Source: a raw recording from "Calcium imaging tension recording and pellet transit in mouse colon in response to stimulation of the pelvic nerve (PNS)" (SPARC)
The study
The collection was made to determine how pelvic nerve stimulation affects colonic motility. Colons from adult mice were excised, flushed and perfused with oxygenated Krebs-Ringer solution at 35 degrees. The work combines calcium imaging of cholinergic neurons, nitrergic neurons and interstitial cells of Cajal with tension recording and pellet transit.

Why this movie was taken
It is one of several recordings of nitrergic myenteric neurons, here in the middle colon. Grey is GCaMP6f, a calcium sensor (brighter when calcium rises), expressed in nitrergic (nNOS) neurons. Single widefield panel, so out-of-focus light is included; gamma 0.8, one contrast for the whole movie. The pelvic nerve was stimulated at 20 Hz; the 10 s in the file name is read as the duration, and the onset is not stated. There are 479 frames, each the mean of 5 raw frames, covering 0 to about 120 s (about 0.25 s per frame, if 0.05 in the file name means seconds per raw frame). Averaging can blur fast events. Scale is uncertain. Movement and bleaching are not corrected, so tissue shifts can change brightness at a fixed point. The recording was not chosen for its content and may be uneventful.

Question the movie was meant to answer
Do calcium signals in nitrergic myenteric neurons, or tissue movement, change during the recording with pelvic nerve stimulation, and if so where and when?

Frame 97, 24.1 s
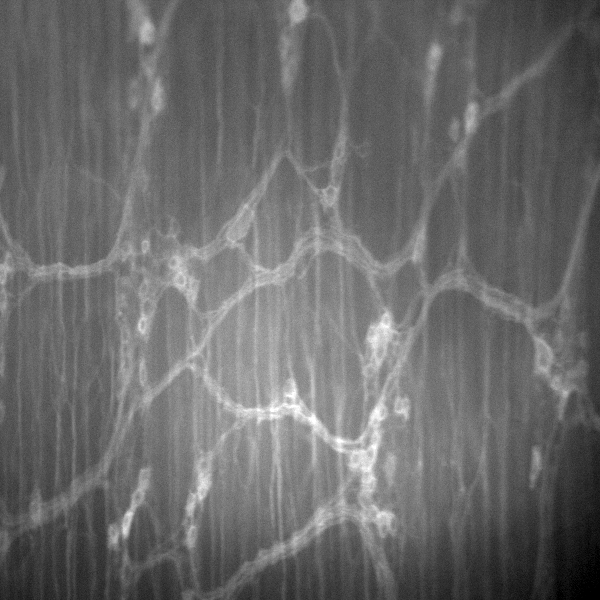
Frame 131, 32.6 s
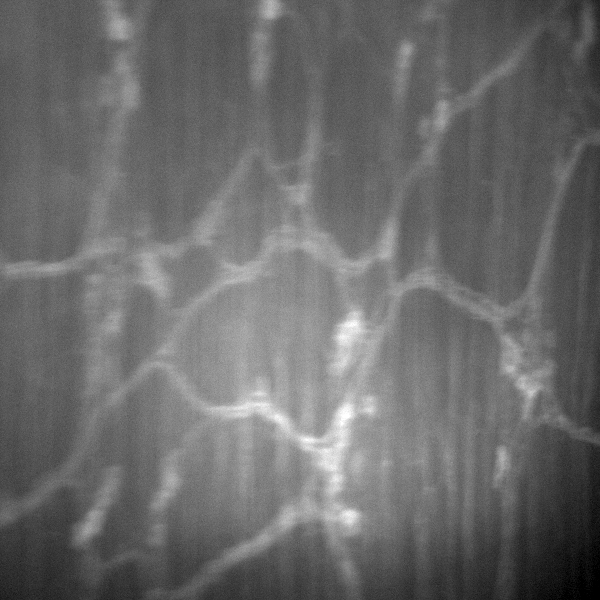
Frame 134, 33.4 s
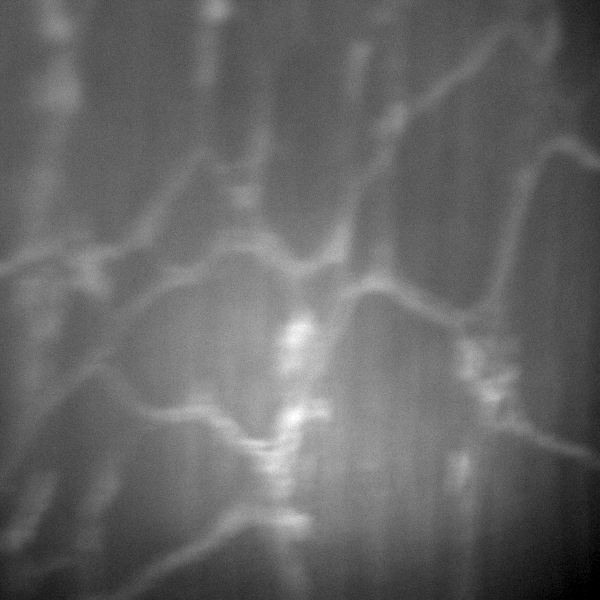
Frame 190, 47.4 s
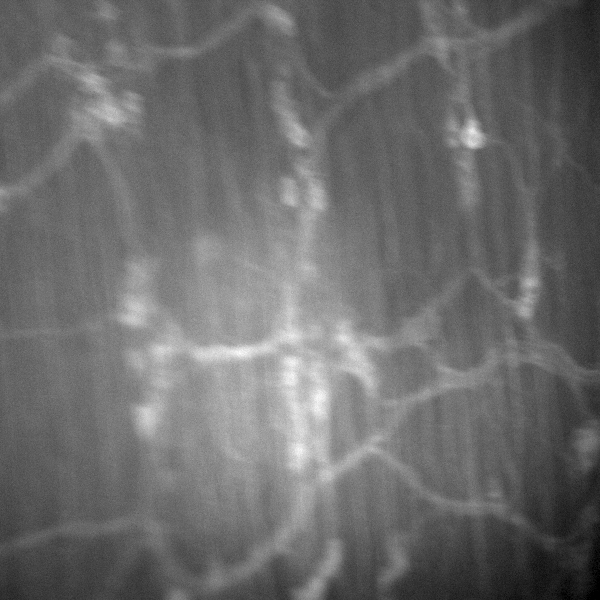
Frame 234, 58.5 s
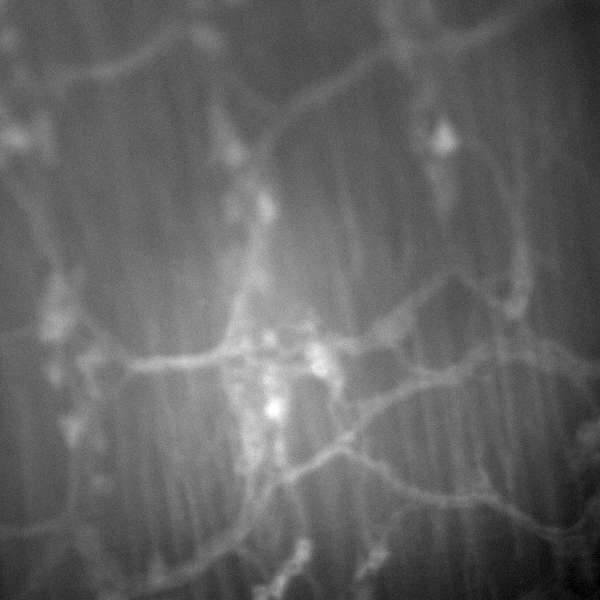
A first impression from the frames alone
One nitrergic neuron switches on during the contraction while its neighbour fades. Seen: a plain ring at 34.9 s becomes a filled, saturated soma by 36.2 s. It still clearly outshines its surroundings at 40.9 s and 42-43 s, after the ganglion has moved off the best-lit spot and blurred. The adjacent, formerly brighter cell does not follow it. Established: other work on this preparation reports that a minority of nitrergic neurons start firing just after contraction begins while others fall silent. Inference: this may be one cell of a recruited subtype, such as a descending interneuron or a stretch-sensitive cell. It switches on 3-4 s after the wall starts moving, which favours recruitment by the motor programme or by stretch over direct pelvic drive.

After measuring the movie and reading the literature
A gut neuron lights up during a contraction
While the bowel wall contracts, one large nitric-oxide neuron becomes brighter than three cells near it and later returns to normal, which fits a contraction-activated class of neuron already described in this preparation.

Three tests that would settle the cause cannot be run here: no calcium-insensitive label was recorded, the stimulus time is unknown, and there are no drugs. What follows is therefore about brightness; calcium is inferred.

Nitrergic neurons in the colon are active between contractions. When a contraction comes, about half stop and a smaller group starts firing (PMC11937701). The first reader proposed that one such switch is visible here.

The brightening is seen, in one of four somata scored. At rest the large upper cell is 0.90 times as bright as the small cell beneath it, never above 0.97 in 46 frames; at 42-43 s the ratio is 1.38, and late in the movie 0.9 again. It gains on three of three nearby cells and on a fibre tract after correcting for uneven light, and in frames taken at the same place in the field. Strong blur alone leaves the ratio at rest. The correction is imperfect: one neighbour also rises 10%, leaving a gain of about 23% against it.

Two parts of the description fail. The saturated soma at 36.2 s appears as the ganglion crosses the best-lit spot, where its neighbours also hit the display limit. That saturation comes from fixed contrast and light, so onset is only known to lie 2-8 s after movement starts. And none of three neighbours falls across the rise, although a small fall in the cell below is not excluded. Averaging five raw frames blurs fast events but cannot create a change lasting seconds; no projection was used.

The cell is not alone. In recording 0525, with cells chosen before the event, 3 of 13 trackable somata rose at least 1.3-fold and 0 of 7 fibre tracts did. In 0527, one of four cells chosen by eye rose cleanly. Recording 0124 was not scored.

The best reading, at about 80%, is the published 'on' nitrergic neuron: about 40% of nitrergic cells, starting just after the larger movement, the long-lasting ones with large somata. An earlier study saw nNOS neurons fire long trains at complex onset and suggested interneurons. Stretch, the motor programme and pelvic input cannot be told apart, and the cell's identity is untested.

All that may be new is pelvic stimulation as the trigger in nitrergic cells. The passages read detail it for cholinergic cells (Fig 7), but the paper says that subtypes are shared across stimuli. This is an ordinary example of a known response.

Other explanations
1. Bright spot plus clipping: explains the saturated look at frames 145-161, where neighbours clip too, but not A/B 1.38 at 169-173, when A is 6% clipped or less. Sole cause about 6%.

2. Focus or tilt: may add to the ratio, since small rings lose more to blur and D changes by 10%. But blurred frames 134-137 stay at 0.91-0.96, and A gains on the broad tract. Sole cause about 9%.

3. Neighbour fading drives the ratio: 0 of 3 neighbours fall across the rise. About 3%.

4. Among calcium causes, motor programme, stretch and direct pelvic drive cannot be separated. The first reader's argument from a 3-4 s delay fails because the delay is 2-8 s.

5. Descending interneuron or stretch-sensitive identity: untested. PMC4639702 suggests an interneuron subclass for similar cells.

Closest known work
PMC11937701 (opened), the nearest. Same: nitrergic GCaMP6f in middle colon, 'on' cells starting just after movement beside 'off' cells, 'long on' cells larger. Differs: nitrergic responses to pelvic stimulation are not described separately in the passages read. That is all that is left as new.

PMC4639702 (opened). Same: some quiet nNOS neurons fire long trains at complex onset while others reduce firing; likely interneurons. Differs: spontaneous complexes, GCaMP3.

PMC3388088, PMC4602087 (abstracts only): mechanosensitive enteric neurons, a possible stretch mechanism; not this experiment.

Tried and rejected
- Onset from frames 145-161: A, B and G all clip.
- Core-to-ring ratio for nucleus filling: about 1.0 throughout, even where a ring is visible; uninformative.
- Background-subtracted ratio to F: unstable where F is near background.
- Frames 174-177: sheared by motion; A/B there was 1.16, 1.05, 1.34, 1.44.
- Half-maximum soma area at frames 128 and 152: regions merged.
- Return at 67-82 s: edge of frame, only frames 305-308 trusted.
- 'topR' cell in 0527: not in track before frame 164.
- Two soma seeds in 0525 with lost tracking (minimum match 0.71-0.72).

